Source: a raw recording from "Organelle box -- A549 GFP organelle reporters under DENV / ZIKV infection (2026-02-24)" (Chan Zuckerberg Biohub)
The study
Live A549 human lung adenocarcinoma cells, each well carrying one GFP-tagged organelle marker, were imaged in 3D every 6 h on a spinning-disk confocal in two uninfected replicate wells, one dengue-infected well and one Zika-infected well per marker. The virus dose is not given; filming began a few hours after virus was added to the infected wells.

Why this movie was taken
It is one uninfected control field (well B1) among 35 listed for this marker: 18 uninfected, 8 dengue, 9 Zika. It serves as a baseline for the infected wells and was not chosen for any event. Left: GFP-tagged MAP4, a marker for microtubules, as the archive's maximum projection, which may not span the cells' whole depth; gamma 0.7, and the brightest parts can saturate. Right: label-free phase of the same field, one plane. Four frames, at 0, 6, 12 and 18 h after the first; 0.352 µm per pixel. Cells can move, divide or detach unseen between frames. Contrast is fixed; bleaching, drift and focus are not corrected. Virtual-stain channels are not shown.

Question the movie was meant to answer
How do the microtubule marker, cell shape and cell coverage look over 18 h without virus, as a comparison for infected wells?

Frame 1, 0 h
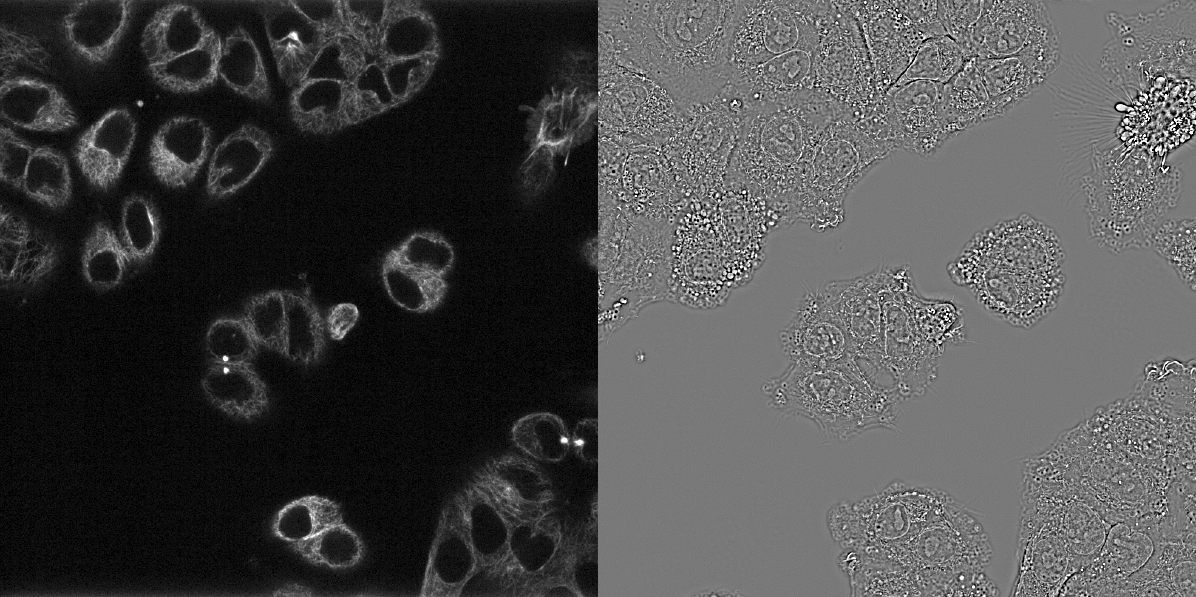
These A549 cells, an epithelial line from a lung adenocarcinoma, grow as adherent islands held together by cell–cell contacts, covering about 61% of this field. Their microtubules give shape, carry organelles and build the spindle at division. MAP4 binds along the microtubule lattice and stabilises it, so GFP-MAP4 reports the array. Dengue and Zika are known to reorganise microtubules during infection (PMC4546964, PMC8699624); this uninfected field shows what growth and time in culture do alone.

Most cells are in interphase: MAP4 forms a fine mesh around dark nuclei that exclude it, often denser on one side, probably near the centrosome. In one upper-island cell it makes a bright focus in a nuclear notch, with microtubules fanning out. Phase shows cytoplasm spreading well beyond the MAP4 signal, so the projection probably misses much of the thin basal periphery, and dim edges need not lack microtubules.

The population is proliferating. Two sister pairs, one in the central island and one at the lower right, carry paired bright MAP4 spots across their shared border, as expected of bundled microtubules flanking a midbody in late cytokinesis. One granular cell at the upper right is already in trouble: it is blebbing, long retraction fibres trail from its edge, and thick MAP4 bundles cross its body. Flat neighbours lie against it. Cell-free gaps between islands leave room to spread.

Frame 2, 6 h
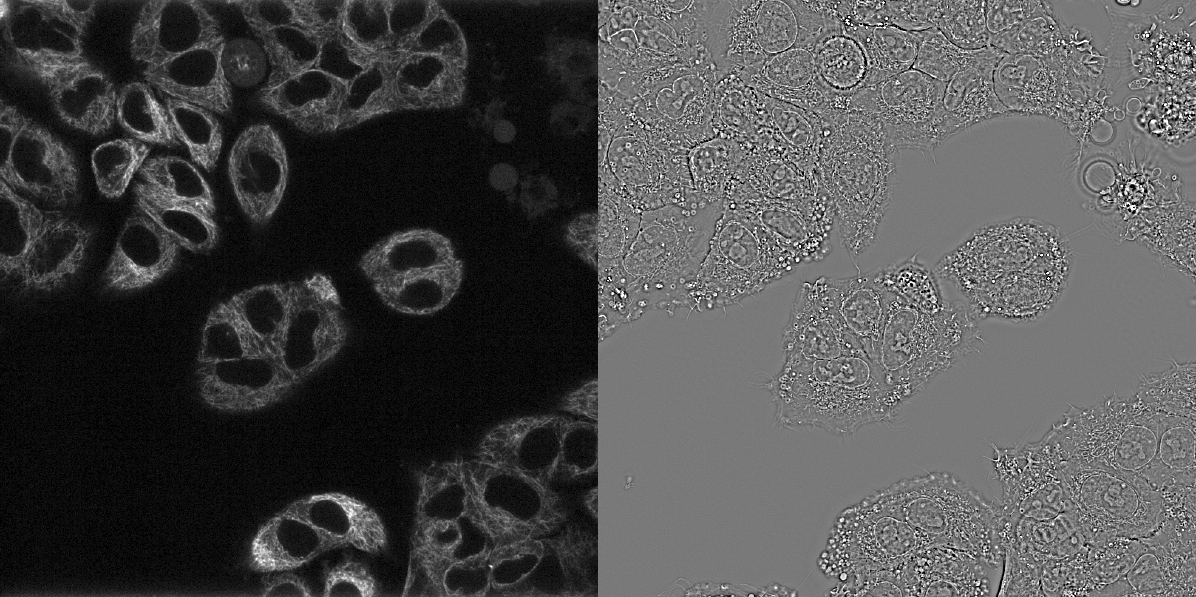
The population keeps cycling and spreading. Both sister pairs have lost their paired MAP4 spots, so their midbody bundles have been dismantled, probably with abscission. The central sisters are now broad and flat with a straight shared border, their MAP4 rebuilt into interphase mesh. Beside the upper island a cell has rounded up in phase, with dim diffuse MAP4 around short central bars: probably a mitotic spindle, since phosphorylated MAP4 is known to detach from microtubules (PMC6743305). Another close pair in the lower-right island has one small bright MAP4 spot at its border, perhaps a midbody remnant. The left group has more small, narrow, closely paired cells than before, several with parallel MAP4 bundles, suggesting unseen divisions, though migration could contribute.

Cells now cover about 68% of the field. One tapers toward the central island, which nearly touches the neighbouring pair, and the two lower islands meet. The wider mesh fits spreading, but could partly reflect a different sampled depth.

Death at the upper right now probably involves three adjoining cells. The blebbing cell has lost its thick bundles, and its flat neighbours above and below seem to have shrunk into granular bodies. All three keep only faint MAP4, and balloon-like blebs hold it without visible filaments. No virus is needed for this.

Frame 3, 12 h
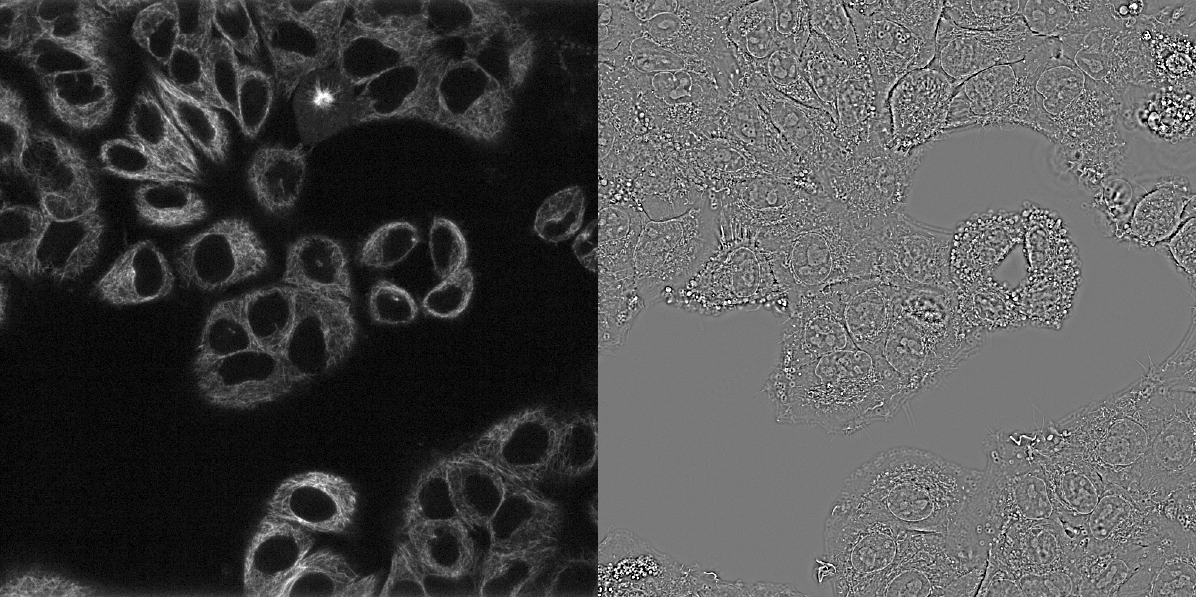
The culture keeps dividing, and the islands are joining into one sheet that covers about 75% of the field. The neighbouring pair has become four smaller cells around a small gap, most simply because both cells divided within these 6 h. Their MAP4 is already an interphase rim around each nucleus, with small bright spots in two of them that could be midbody remnants or centrosomes.

The rounded cell beside the upper island is gone, and narrow cells with interphase mesh occupy its place. This supports mitosis, although the division itself went unseen. At that island's lower edge, another cell now has diffuse MAP4 around one bright star-like focus and no clear nuclear outline in phase, probably an early spindle or one viewed end-on.

Cells from the upper left have reached the central island, which now touches the four-cell cluster, so migration is closing gaps as well as growth. The crowded upper-left cells were already narrow at 6 h; their aligned microtubules now form long converging bundles, perhaps under tension. At the upper right, two granular bodies remain with almost no MAP4, while the lower one is gone and compact cells with interphase mesh now lie next to its place.

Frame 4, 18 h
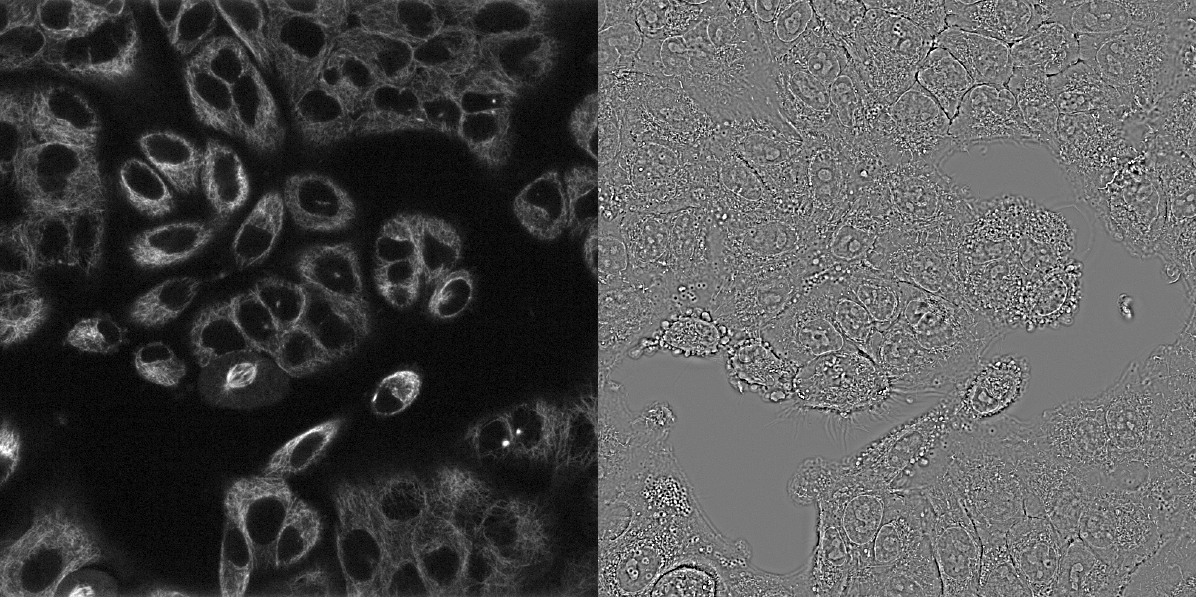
The untreated cells are still dividing, and the central island shows it best. Its four 12 h cells are now probably six: where two single nuclei lay there are two pairs of smaller nuclei, most simply two completed divisions. The broad lower cell is in mitosis, with a bipolar MAP4 spindle of thick fibres in a diffuse cytoplasmic pool, consistent with prometaphase or metaphase. If it is the lower sister seen in late cytokinesis at 0 h, its next mitosis came after about 18 h, while its sister is still in interphase. A rounded cell at the lower-left border also has a bright, spindle-like structure. In the lower-right island, paired MAP4 spots probably flank another midbody.

The star-like focus in the upper island is gone and interphase mesh fills its place, supporting mitosis although its division went unseen.

The four-cell cluster has filled its central hole without shrinking, so its cells spread inward. Elongated cells reach between the lower and central islands, the upper gap has shrunk, and coverage jumps to about 90%. The upper-left cells no longer show long converging bundles, though their nuclei are still oval; rearrangement or a different sampled depth could explain this. Uninfected cultures can therefore show rounding, diffuse MAP4, polarised mesh and occasional death.

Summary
These A549 cells rebuild one microtubule array for two tasks. In interphase, MAP4 marks a mesh around the nucleus. In mitosis, this gives way to a spindle within a diffuse MAP4 pool, consistent with the known detachment of phosphorylated MAP4 from microtubules (PMC6743305).

At 0 h the cells formed separate islands, and two sister pairs carried the paired MAP4 spots of late cytokinesis. By 6 h those spots were gone, the central sisters had regained interphase mesh, and a rounded, probably mitotic cell appeared above. By 12 h a neighbouring pair had become four cells, probably by division, and another cell held a star-like MAP4 focus. By 18 h two of the four central-island cells had probably divided and a third had a clear bipolar spindle; another spindle was probable elsewhere, and a new midbody pair appeared.

Meanwhile spreading, migration and probably division joined the islands, leaving only reduced gaps. Death was local: one granular cell was already blebbing at 0 h, probably three adjoining cells were dying at 6 h, and two remnants were left at 12 h.

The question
This movie answers it partly. Without virus, most cells keep a perinuclear MAP4 mesh in all four frames, interrupted by midbodies (0 and 18 h, perhaps a remnant at 6 h) and spindles or probable spindles (6, 12 and 18 h). Shape varies with position and time: cells flatten, crowd into narrow forms (from 6 h) with converging bundles (12 h), or bridge gaps (18 h). Coverage in phase rises from about 61% to 68, 75 and 90%, although the cells are not fully confluent. Dense mesh on one side of the nucleus, rounding, diffuse MAP4 and a local cluster of deaths are therefore not virus-specific. One field sampled every 6 h cannot give rates of division or death, and incomplete depth limits comparison of MAP4 intensity or peripheral microtubules.

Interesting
1. Neighbours may divide close together, but not always. Both cells of the isolated pair probably divided between 6 and 12 h, giving four cells around a hole that closed by 18 h, and two central cells probably divided between 12 and 18 h. Yet of the central sisters in late cytokinesis at 0 h, apparently only one was in mitosis at 18 h. I am fairly confident of the divisions, less of identities or synchrony. Imaging every 10 minutes with a nuclear label would test it; a junction marker would show whether the hole was a lumen or just an uncovered gap.

2. Crowded upper-left cells, already narrow at 6 h, showed long converging MAP4 bundles at 12 h that were not seen at 18 h, although their nuclei stayed oval. Crowding or pulling by migrating neighbours could orient microtubules, but a different sampled depth could also hide the bundles. The cause is a guess. Full-depth imaging would test the loss; traction-force imaging, or inhibiting myosin, would test the pull.

3. MAP4 is brighter in several narrow or compact cells than in broad ones, notably at 18 h. This could reflect thickness, sampled depth, reporter level or denser bundling. The difference is clear, its cause unknown. Full-depth stacks with tubulin co-staining and a volume marker would separate these, and matter before any brightness is attributed to infection.

